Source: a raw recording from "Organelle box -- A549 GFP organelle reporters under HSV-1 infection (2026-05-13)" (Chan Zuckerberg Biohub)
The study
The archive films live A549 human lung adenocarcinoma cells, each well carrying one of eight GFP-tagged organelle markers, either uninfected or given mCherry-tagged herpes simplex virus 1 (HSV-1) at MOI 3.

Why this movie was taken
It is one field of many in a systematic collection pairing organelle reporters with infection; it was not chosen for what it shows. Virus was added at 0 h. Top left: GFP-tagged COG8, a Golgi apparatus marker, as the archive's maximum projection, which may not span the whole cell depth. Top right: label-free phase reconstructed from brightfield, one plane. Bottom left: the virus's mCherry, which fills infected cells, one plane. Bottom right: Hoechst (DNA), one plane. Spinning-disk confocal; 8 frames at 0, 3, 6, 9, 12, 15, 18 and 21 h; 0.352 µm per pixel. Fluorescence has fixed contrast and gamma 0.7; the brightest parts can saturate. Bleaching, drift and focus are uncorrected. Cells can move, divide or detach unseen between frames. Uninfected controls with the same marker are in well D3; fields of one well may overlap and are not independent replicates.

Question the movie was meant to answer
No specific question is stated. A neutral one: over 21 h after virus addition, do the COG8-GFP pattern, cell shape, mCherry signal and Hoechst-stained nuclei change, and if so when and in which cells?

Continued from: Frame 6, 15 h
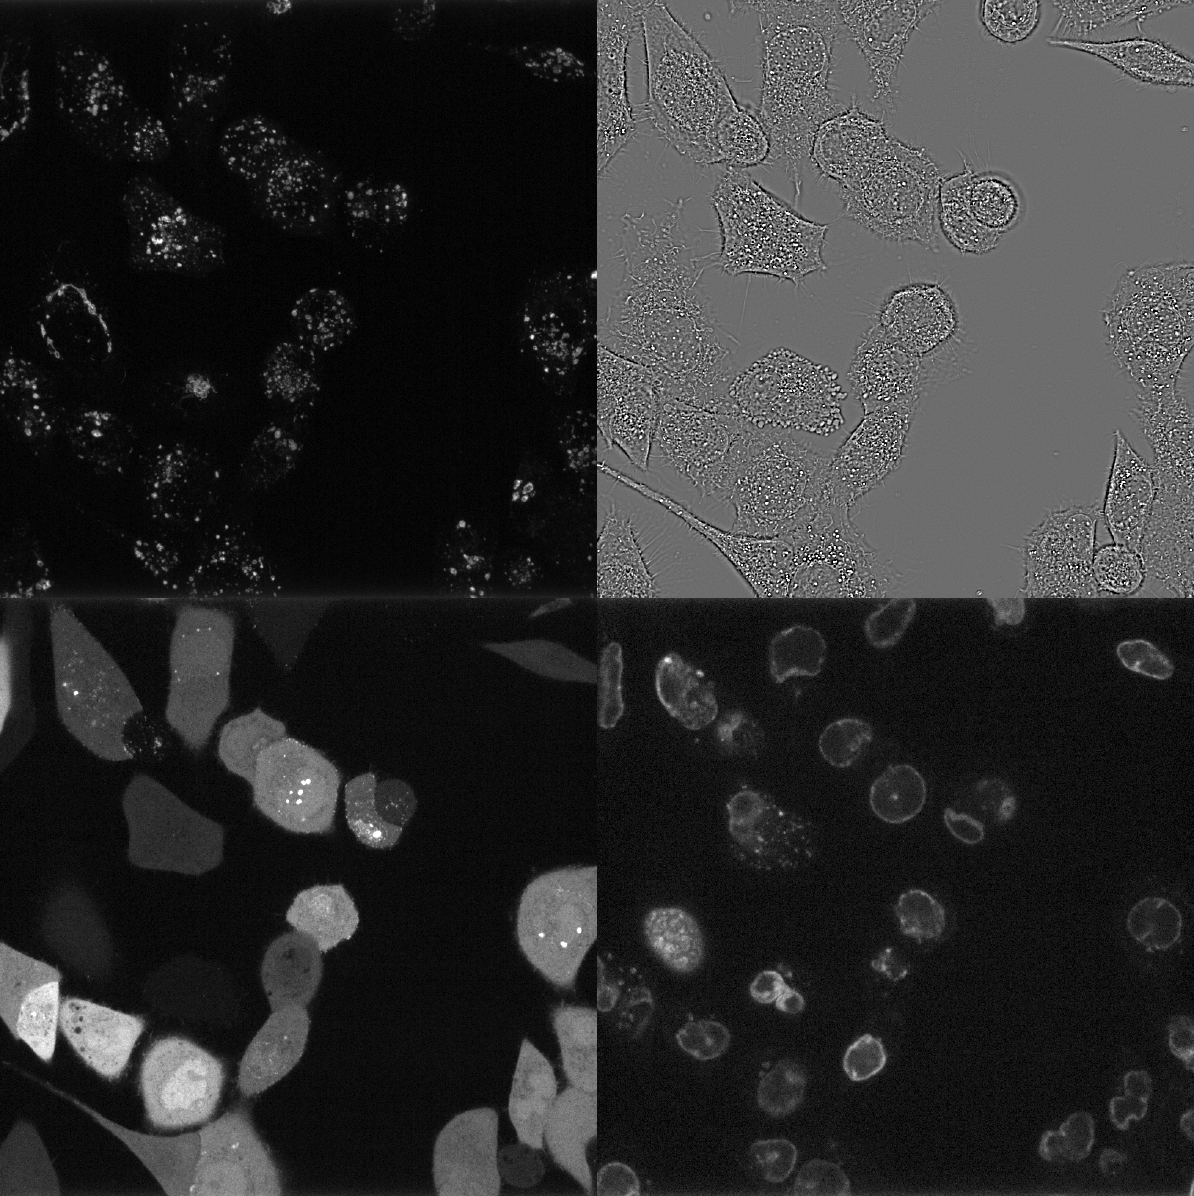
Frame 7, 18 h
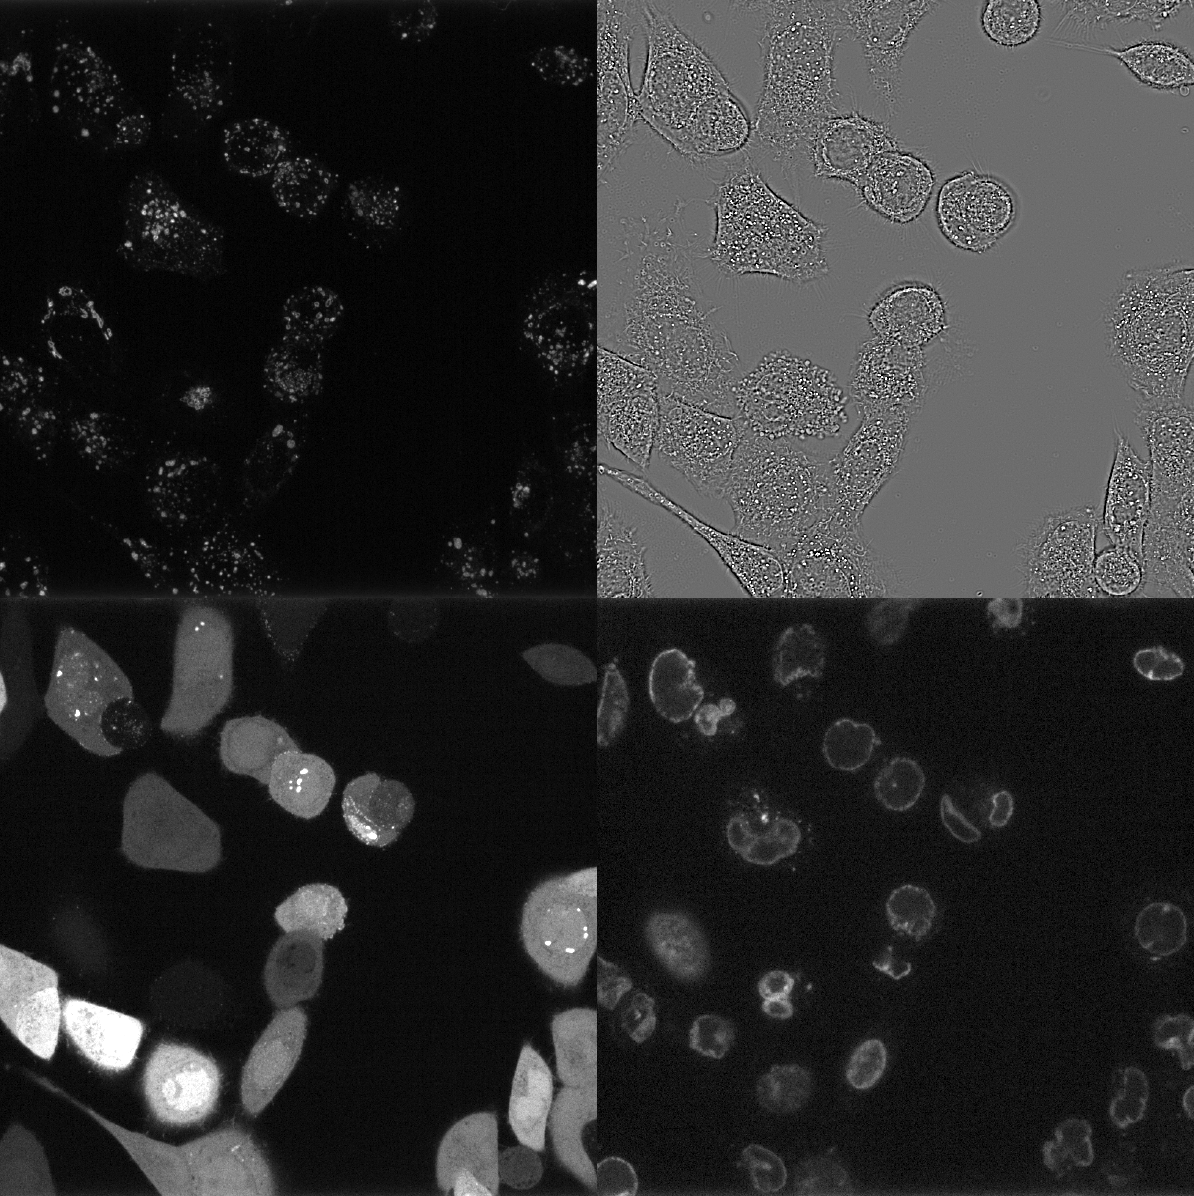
Some infected cells now lose their spread shape, probably as late infection weakens adhesion and the cytoskeleton. The bright neighbour of the elongated cell, broad at 15 h, has contracted into a ball while keeping its nuclear mCherry foci and scattered COG8. The pair's larger cell, which drew in earlier, has shrunk further to a cap on its partner. The upper-right spindle has shortened to an oval trailing a thin process. Others stay flat, including the respread granular cell, so rounding does not follow Golgi dispersal on a fixed schedule.

At the patch edge, the crescent-shaped cell and its round partner now share one nearly circular outline. Their mCherry levels have come closer, but a sharp boundary remains and each keeps its own hollow nucleus, arguing against full cytoplasmic fusion and for wrapping or partial engulfment. The speck-bearing cell beside the upper-left cell has bright, lobed nuclear bodies and now a faint diffuse mCherry glow, so it is probably infected itself, though it may also be dying.

One lower-left cell brightens to near saturation, so viral protein is still accumulating. The left cell's mCherry stays very faint, but its Golgi arch has broken into shorter pieces and ring-like bodies, so its reconnection was not stable. The elongated lower-middle cell retains a few enlarged COG8 bodies, possibly swollen Golgi remnants.

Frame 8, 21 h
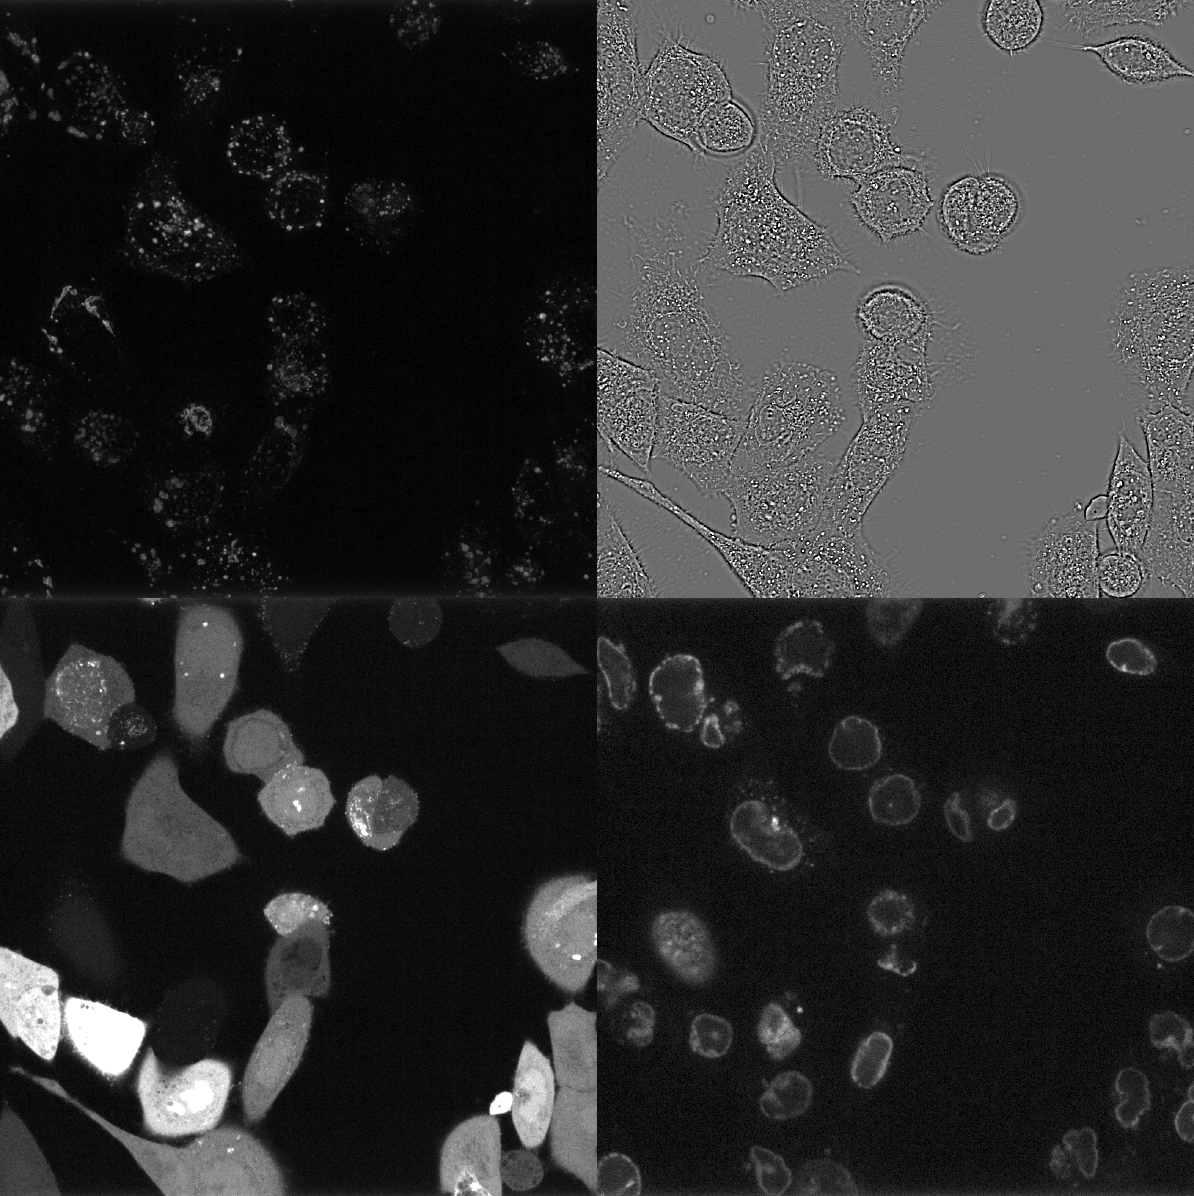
By 21 h, infected cells are still changing shape in both directions, so late contraction is not a one-way loss of adhesion. The elongated cell's neighbour, balled at 18 h, has re-spread slightly to an angular outline, and the granular cell has extended a taper. The pair's larger cell, by contrast, is now a small crescent cap on its partner. The upper-left cell has rounded up, its few large mCherry foci giving way to many small specks over and around the nucleus, perhaps viral material redistributing. The small cell against it is now clearly, though dimly, mCherry-positive, supporting late infection.

COG8 remains scattered in most infected cells. The left cell's Golgi has not rejoined into a continuous ribbon: it stays a broken arc of elongated pieces, much as at 18 h. That is still less dispersed than the fine puncta around it, and its nucleus stays chromatin-filled with mCherry very faint. The formerly blebbed cell has also spread, indenting its bright neighbour; its mCherry is barely detectable, its COG8 stays in one coiled cluster and its nuclear lobes now look like one body. Its recovery argues against apoptosis.

The round cell at the top edge continues to gain faint mCherry, consistent with late infection. A small, intensely mCherry-bright body has appeared beside the lower-right spindle, probably a cell fragment or large bleb.

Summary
HSV-1 takes over these A549 cells asynchronously, remodelling the nucleus and Golgi. At 0 h COG8 marks mostly compact juxtanuclear ribbons and nuclei are filled with chromatin. Some cells change Golgi organisation at 3 h, before any mCherry appears. By 6 h a subset of cells expresses mCherry. Hoechst retreats to the rim in several nuclei, including one still mCherry-dark, probably as viral replication compartments displace chromatin (as in PMC6832731). Roughly half the cells or more are positive by 9 h and nearly all by 12 h, when COG8 has broken into puncta in most infected cells. mCherry specks lie over one nucleus at 6 h, become bright foci by 9 h and appear in other nuclei from 12 h; by 15-21 h some cells near saturation while neighbours stay dim. Shape follows no single course: many cells retract early, some round up late, and others respread. Two cells with very faint mCherry stand apart. One keeps a chromatin-filled nucleus and a Golgi that partly reconnects and breaks again; the other keeps clustered COG8 and recovers from blebbing.

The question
All four features change. mCherry appears between 3 and 6 h and reaches nearly all cells by 12 h. Hoechst hollowing is visible from 6 h and widespread by 9-12 h. COG8 dispersal starts in a few cells at 3-6 h, is general by 12 h and persists to 21 h; the two faintest cells escape fine dispersal. Retraction is clear at 6 h but includes mCherry-dark cells, and later shape changes go both ways. Two uninfected fields imaged alongside show none of this: no cell-filling mCherry, few hollow nuclei, compact ribbons except in dividing cells, and cells that multiply and close the gaps. Total COG8 signal falls by about half here and in two other infected fields of this well, but by under a tenth, or not at all, in the controls, so bleaching alone is an unlikely explanation. The changes therefore go with infection at the level of the well. Cause within single cells remains unproven: three-hour gaps blur the order of events, cells can be misidentified between frames, and there is one infected and one control well.

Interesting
1. The left cell scatters its Golgi (3-6 h), largely reconnects it as a perinuclear arch (15 h), then breaks it again (18-21 h), while keeping its chromatin and with mCherry flat from 9 h. This may be abortive or restricted infection, which occurs in a fraction of HSV-1-exposed cells in culture (PMC6570482). Confidence is moderate for the behaviour, low for the cause. Test: frequent imaging, then staining for ICP4, ICP8 and a late protein.

2. Bright mCherry foci lie over several nuclei from 9 h, are lost again in one cell by 12 h, and differ between cells. They could be viral protein assemblies or an aggregating tag, as some fluorescent VP26 fusions aggregate in nuclei (PMC3432071). Confidence is high that they exist, low about their nature. Test: identify the fusion, then co-stain for ICP8 and capsids with z-stacks.

3. The crescent-shaped cell at the patch edge and its round partner share one outline by 18-21 h but keep a sharp mCherry boundary. This suggests wrapping or engulfment, possibly aiding viral transfer. Confidence is moderate against full fusion, low for engulfment. Test: membrane-labelled mixed cells imaged in 3D, with and without virus.

